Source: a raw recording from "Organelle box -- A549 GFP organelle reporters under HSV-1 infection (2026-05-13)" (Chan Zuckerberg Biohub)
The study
The collection films live A549 human lung adenocarcinoma cells, each well carrying one GFP-tagged organelle marker, either uninfected or given mCherry-tagged herpes simplex virus 1 (HSV-1) at MOI 3, on a spinning-disk confocal.

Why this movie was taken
It is one of 16 fields of the infected LAMP1 well (B3); uninfected control fields come from well A3. It was not chosen for what it shows and may be uneventful. Four panels show one field: top left, GFP-tagged LAMP1 (a marker for lysosomes), a maximum projection that may not span the cells' whole depth; top right, label-free phase, one plane; bottom left, the virus's mCherry, which fills infected cells, one plane; bottom right, Hoechst (DNA), one plane. Scale 0.352 µm per pixel. There are only 8 frames, at 0, 3, 6, 9, 12, 15, 18 and 21 h after virus was added, so cells can move, divide or detach unseen between frames. Fluorescence is shown with fixed contrast and gamma 0.7; the brightest parts can saturate. Bleaching, drift and focus are not corrected. Fields of one well may overlap and are not independent replicates.

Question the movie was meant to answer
Do the LAMP1 signal, cell shape, nuclei and viral mCherry change over 21 h after virus is added, and if so when and in which cells?

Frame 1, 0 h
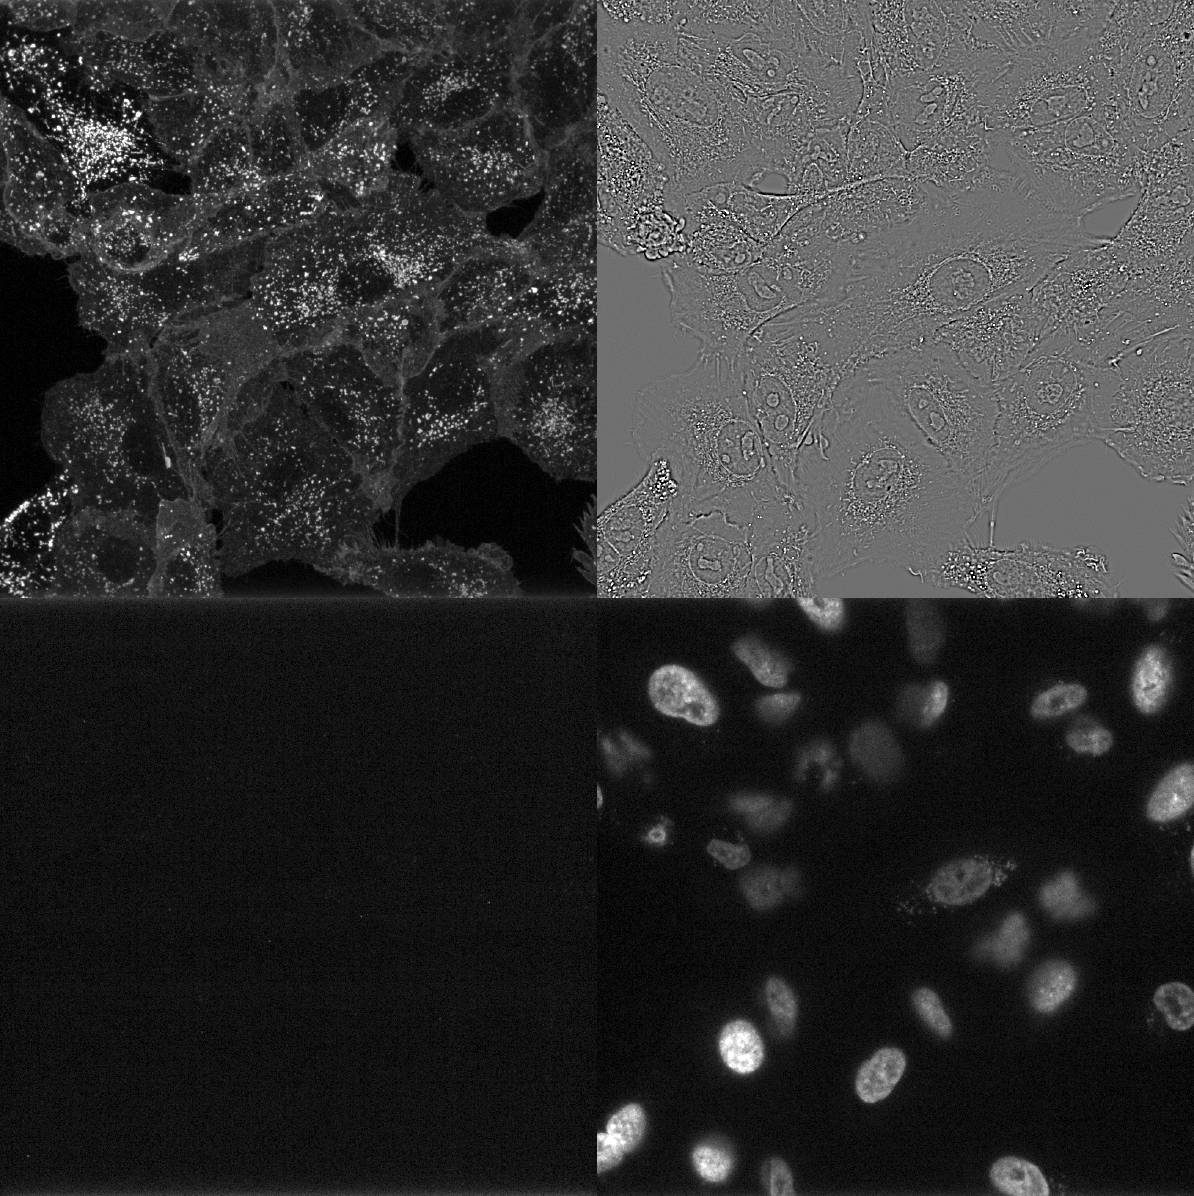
These A549 cells, an epithelial line from human lung carcinoma, form a spread, partly confluent sheet, and they start the experiment looking essentially uninfected. LAMP1 is a heavily glycosylated membrane protein made in the secretory pathway and delivered to late endosomes and lysosomes. Here it marks many separate puncta, densest beside the nuclei and thinning toward the periphery, as expected when motors carry lysosomes both ways along microtubules. Its fainter signal along cell borders probably reflects tagged LAMP1 at the plasma membrane. Two cells, at the upper and lower left, carry much brighter lysosomes, so expression or lysosome load already varies.

Most nuclei are smooth ovals with textured chromatin and clear nucleoli; the blurred ones probably lie outside the single plane. Hoechst puncta around the central nucleus could be dye in acidic organelles or mitochondrial DNA. One compact, granular cell at the left, with a small condensed DNA ring, is probably dying, too early to blame on virus.

HSV-1 is known to deliver its genome to the nucleus, replicate there, remodel chromatin and cytoskeleton, and acquire its envelope from cytoplasmic membranes. No cell shows mCherry yet, which fits the time needed for viral gene expression but cannot reveal whether particles have already entered. The experiment asks which cells switch on the reporter, and whether lysosomes, nuclei and adhesion change with it.

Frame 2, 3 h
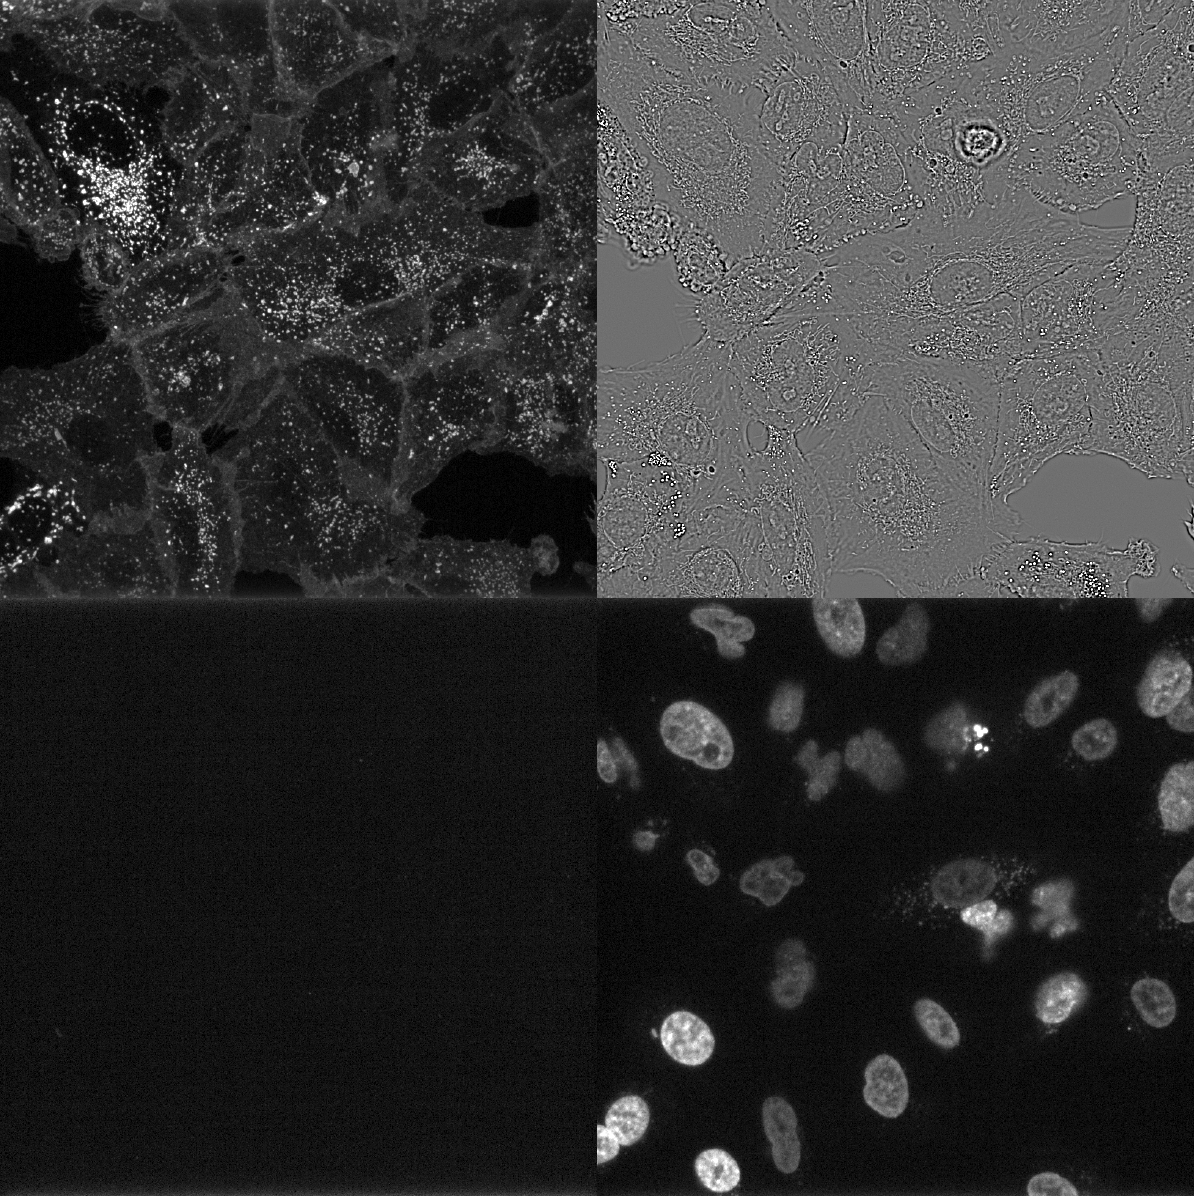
The infection is still silent at the reporter level: no cell shows mCherry at 3 h. HSV-1 immediate-early and early genes are known to be active by about this time, so virus may be working below detection, particularly if the tag reports later expression.

The cells mainly keep moving and spreading. At the left edge, cells have advanced into the open gap, which shrinks from roughly 1,850 to 1,120 µm², and uninfected A549 fields close their gaps in the same way. LAMP1 remains in discrete puncta. In the bright upper-left cell, lysosomes were already massed beside the nucleus at 0 h and are only slightly more compact now, so dynein-driven gathering there probably predates any effect of virus; its neighbours show no matching shift.

One small, rounded body in the upper part of the sheet contains several intensely condensed DNA fragments, suggesting apoptosis; its cause is unknown. Several other nuclei look lobed, but many were blurred before, so sharper focus may simply reveal existing shapes. The central cell's Hoechst puncta now spread through its lysosome-rich regions, modestly favouring dye in acidic organelles over mitochondrial DNA.

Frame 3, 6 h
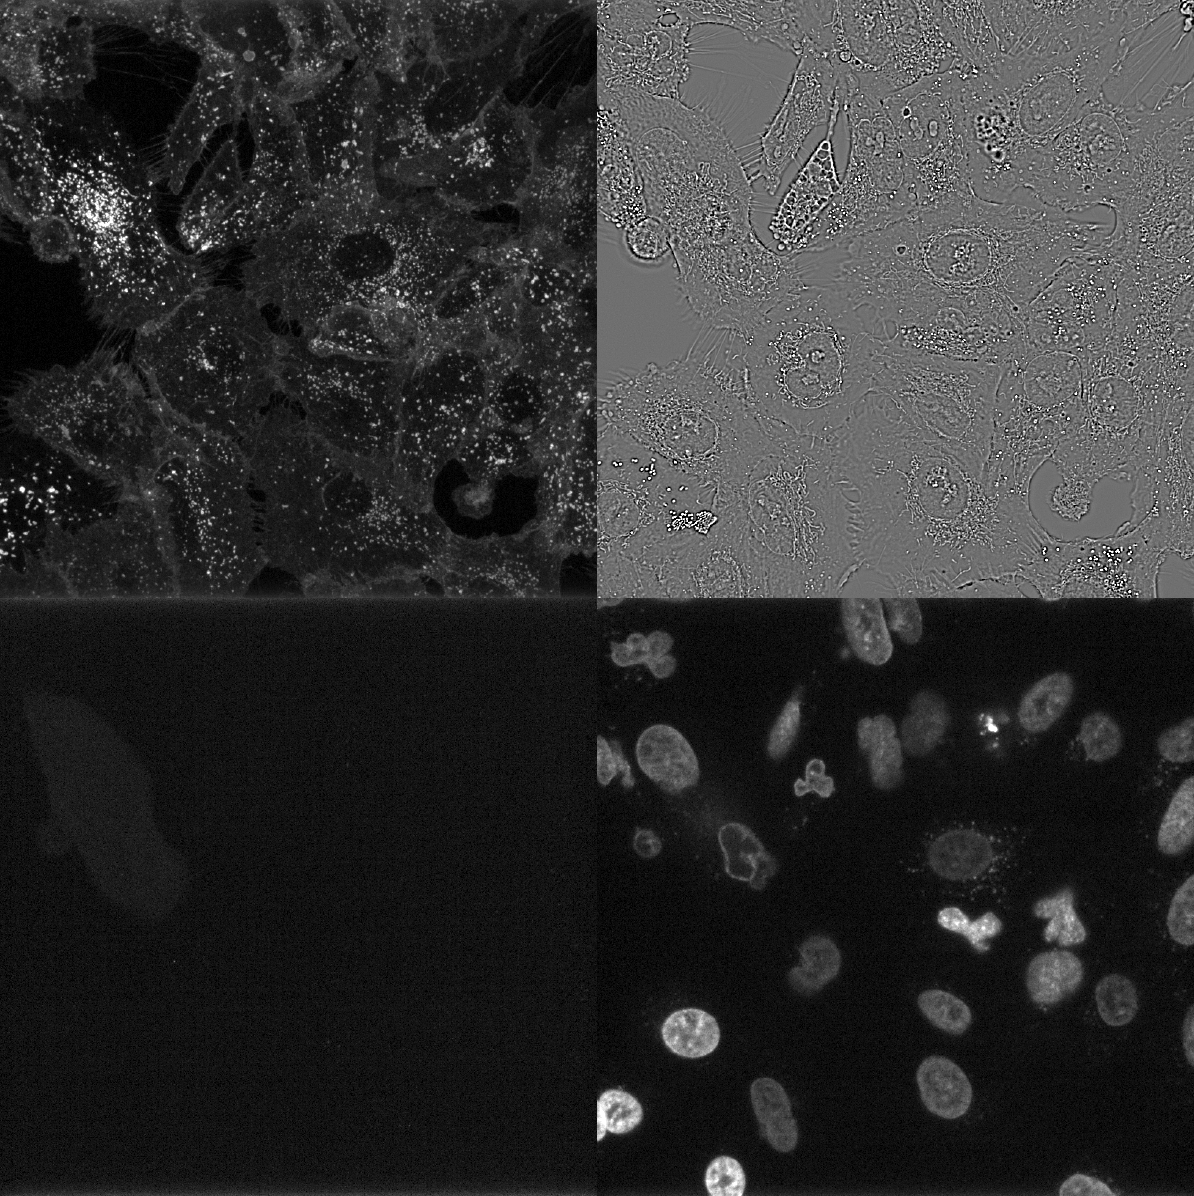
The first infected cell has reached detectable viral gene expression by 6 h. Faint mCherry fills a long cell area at the upper left, including the cell with bright, juxtanuclear LAMP1, and the compact body at its edge is equally faint. The lysosomes are somewhat more compact than at 3 h, but they were already massed there at 0 h, so that clustering cannot be attributed to virus with confidence.

The mCherry-positive area contains two nuclei: one still has textured chromatin, while the lower has a thin DNA rim around a dim interior. That pattern fits chromatin pushed aside by HSV-1 replication compartments. Fusion with the lower neighbour could explain both nuclei sharing mCherry, but two overlapping infected cells remain possible.

Nearby, a narrow, vacuolated cell has shrunk, and retraction fibres border newly opened gaps. Its small trilobed nucleus is already outlined by a bright chromatin rim although the cell has no detectable mCherry, so early infection below the reporter's threshold, stress or unrelated death could be responsible. Elsewhere cells keep advancing into gaps. The apoptotic body has lost its rounded form and its DNA is more dispersed, perhaps through breakdown inside a neighbour.

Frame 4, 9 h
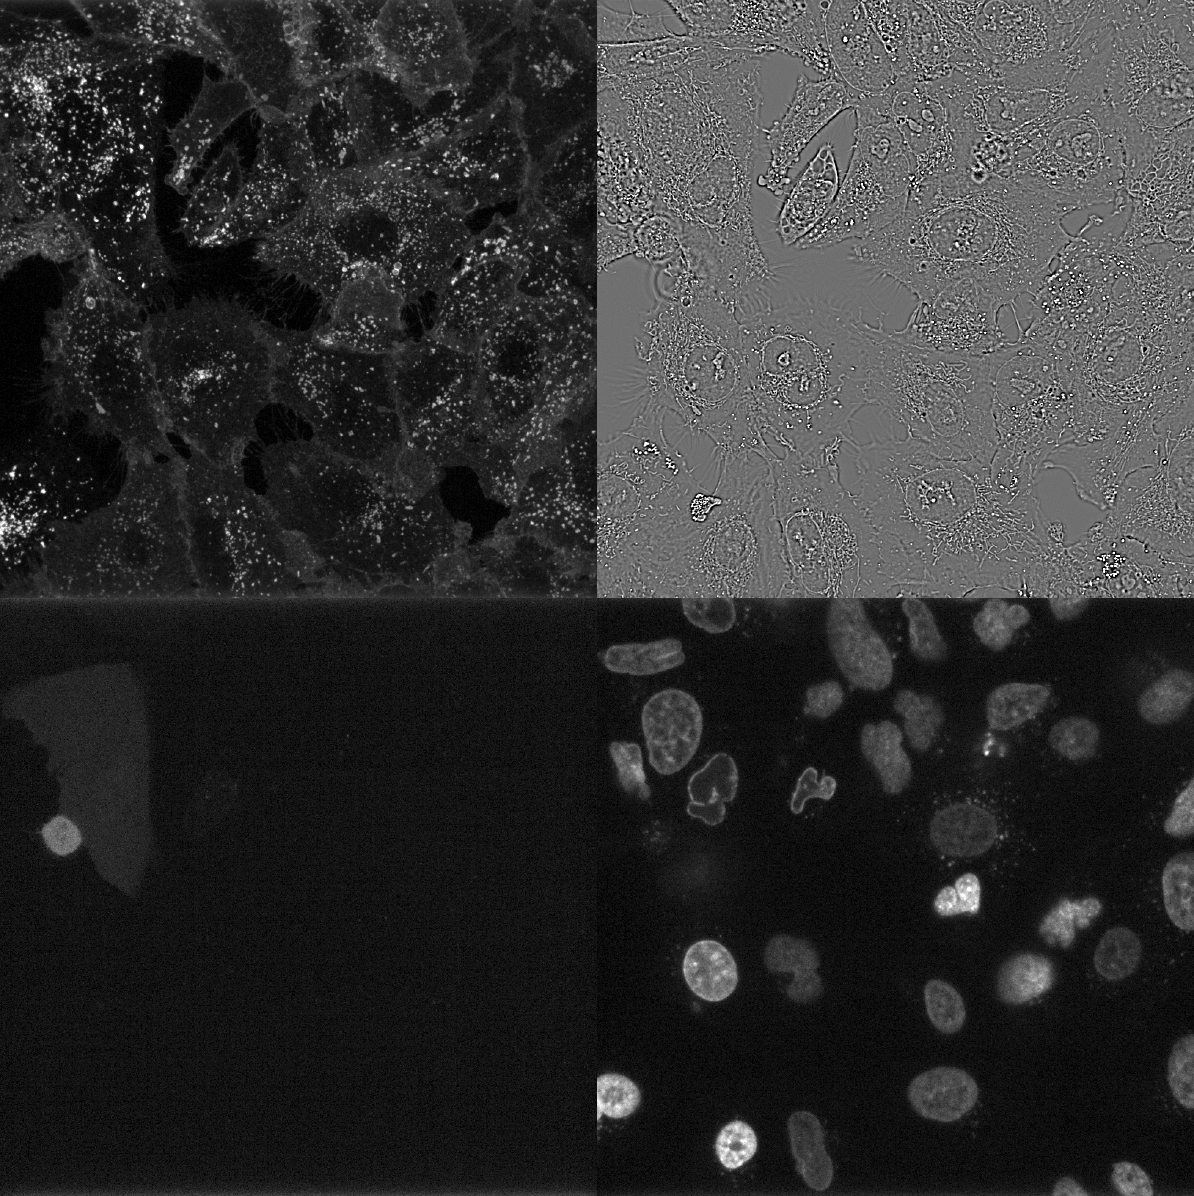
Infection has progressed in the first cell and become detectable in others. The upper-left mCherry area is modestly brighter and still holds two nuclei: the rimmed one remains hollow and more clearly lobed, while its textured neighbour looks larger. Shared cytoplasm remains likely but unproven.

The narrow, vacuolated cell now has very faint mCherry, so its shrinkage and rimmed nucleus at 6 h were probably early infection; its chromatin is now a still thinner edge around a dim interior. Viral replication compartments could push chromatin outward this way, though they are not labelled here. A cell at the upper-left margin is also just above background.

Lysosomes in the first infected cell no longer pack beside the nucleus; they are scattered through a cell that has spread into the former gap. In HSV-1-infected fibroblasts lysosomes gather beside the nucleus early and disperse late (PMC7948757), so virus may contribute, but spreading alone could explain dispersal. The compact, probably dying body beside it has become far brighter in mCherry than its host while its DNA fades; its rounded thickness may boost the signal. Other cells remain mCherry-negative, showing how unevenly reporter onset is timed.

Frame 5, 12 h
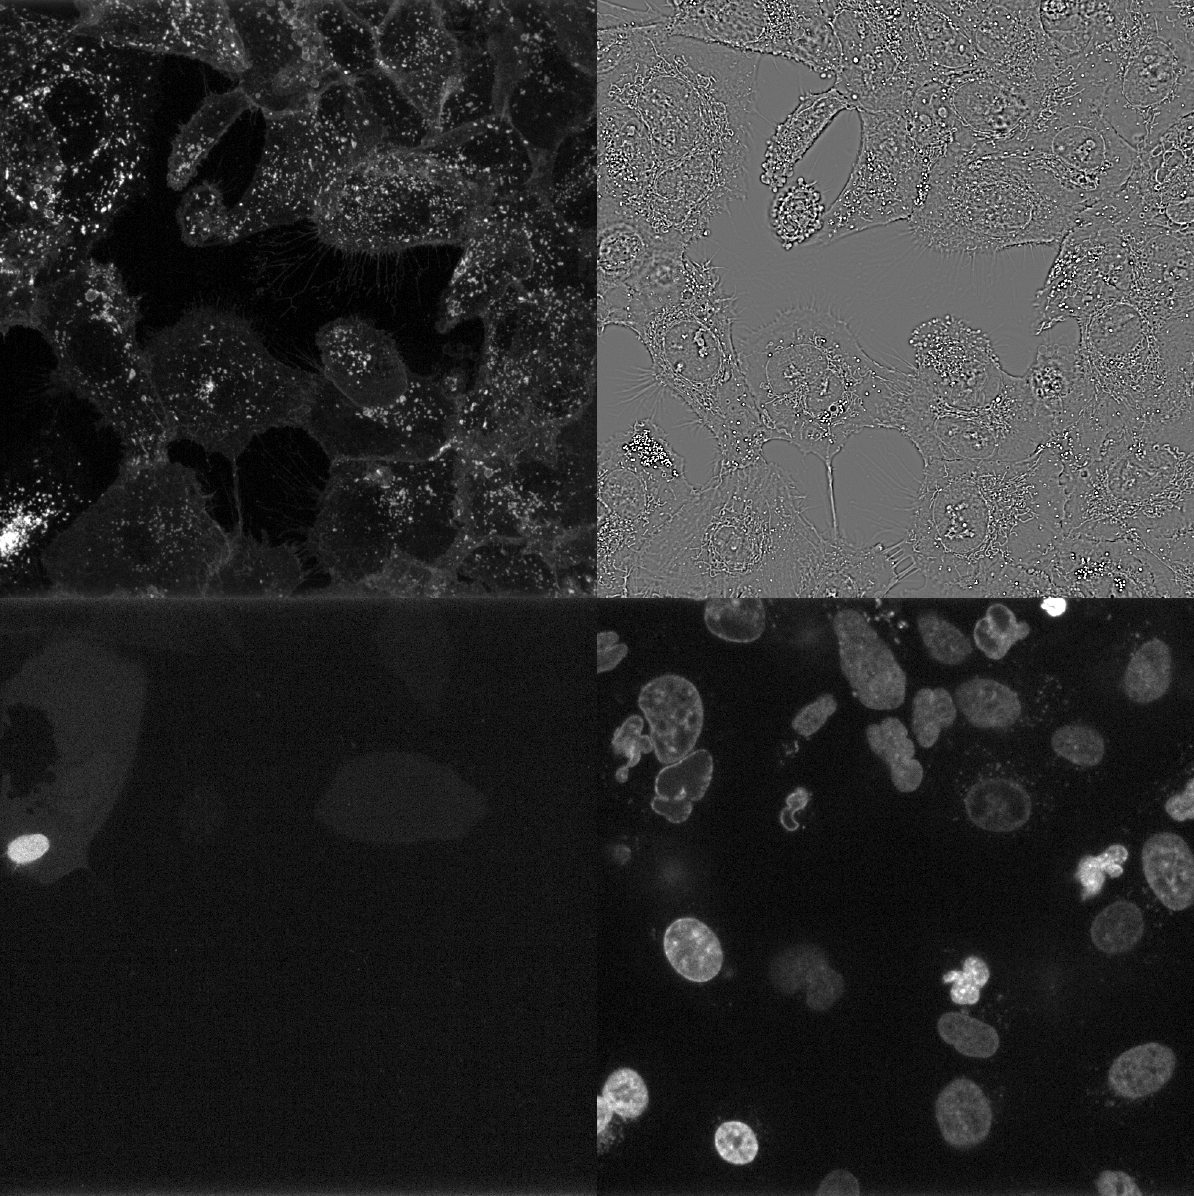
Infection has now become detectable in more of the sheet. The large central cell has switched on faint mCherry, a fainter patch covers a cell near the upper edge, and the cell at the upper-left margin is now clearly positive, with a rim forming around its nucleus. The upper cell's nucleus has hollowed, with chromatin around dim spaces, whereas the central one shows a more distinct rim but keeps internal texture. Expanding replication compartments could explain these changes.

The first infected cell's mCherry now surrounds an mCherry-negative area holding a neighbour's lobed nucleus, so it has spread over or around that cell.

The central cell has contracted into a lens, leaving long retraction fibres across a newly opened gap. HSV-1 is known to weaken adhesion and remodel actin, but the unlabelled cell below moved away too, so separation may involve mechanics or undetected infection. The central cell's LAMP1 puncta look denser, perhaps only because the same lysosomes occupy a smaller area.

The narrow infected cell has collapsed into a granular, rounded body with a shrunken, twisted nucleus, suggesting cytopathic decline, though its mCherry remains faint. The compact dying body is now intensely mCherry-positive with little in-plane DNA, so reporter brightness does not simply track productive infection.

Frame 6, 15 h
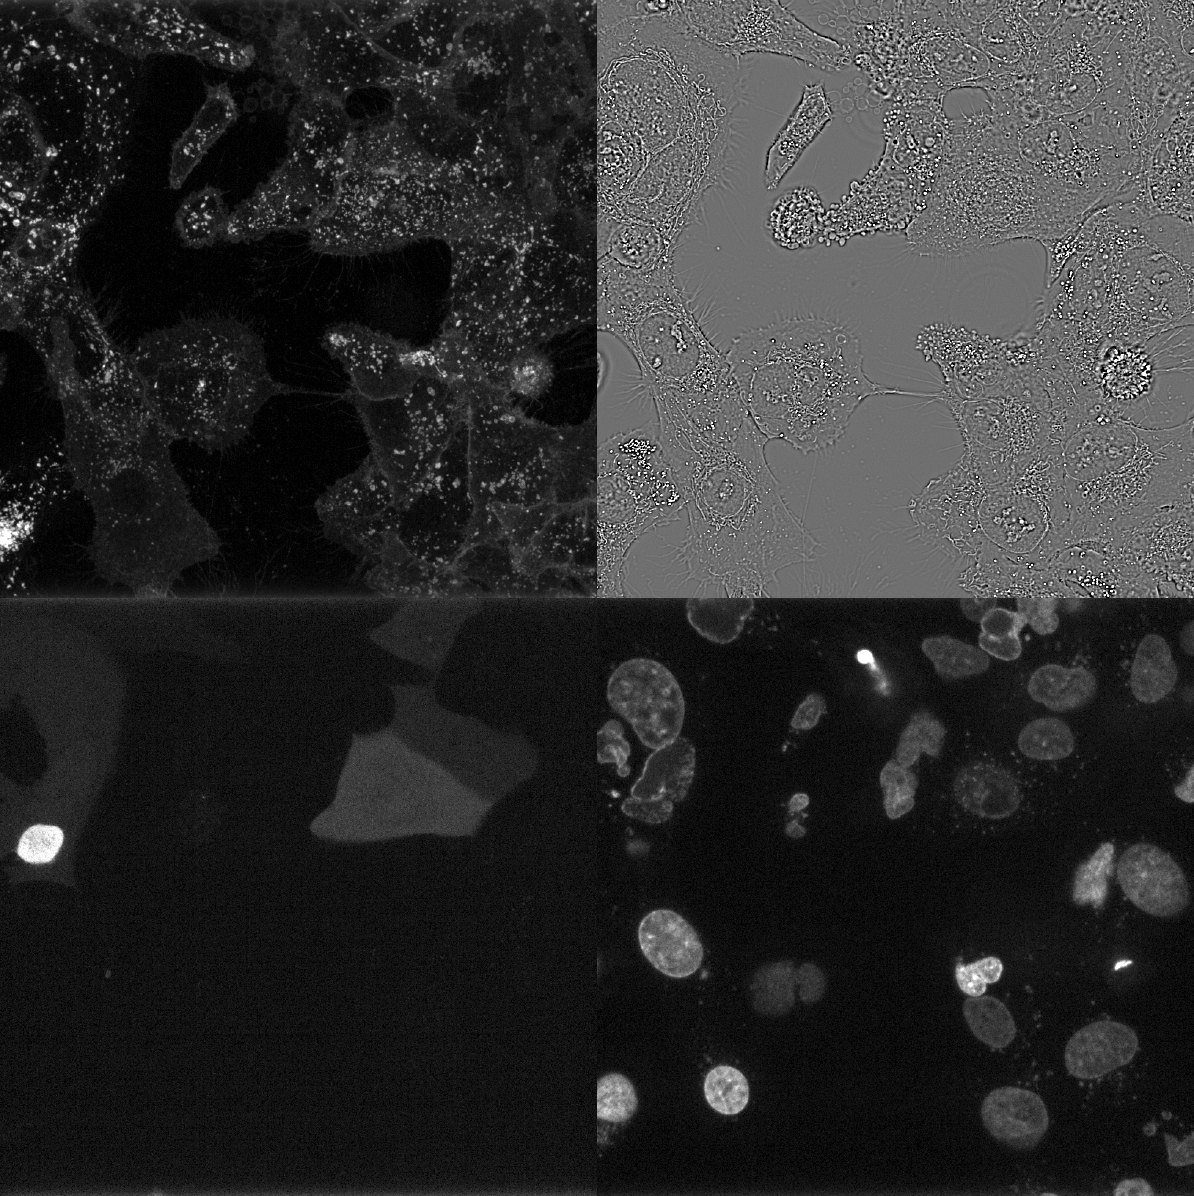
Viral expression is now rising in a cluster of neighbouring cells. mCherry has strengthened in the central and upper cells and become clear in the area between them. The newly positive area holds two oval, textured nuclei, while the upper nucleus has opened into thin-rimmed hollow lobes and the central one has a dim, broken chromatin rim. Expanding replication compartments could explain that contrast; adjacent onset could mean local spread or independent, staggered infections.

The central cell has changed from a lens to a polygon but covers about the same area, roughly 1,500 µm², so its contraction has paused and not clearly reversed. LAMP1 still marks scattered puncta there, with no shared lysosomal shift among infected cells.

Death and detachment are not confined to mCherry-positive cells. Near the upper edge an mCherry-negative cell with a large oval nucleus has become a granular body with a comet-like mass of condensed DNA, and empty vesicles lie beside it. The narrow infected cell's nucleus has broken into small pieces, and the mCherry-negative cell beside it has contracted and become granular and blebbed. At the right, a rounded granular body with a dense DNA sliver sits near where an oval nucleus has vanished, suggesting death, though displaced debris is possible.

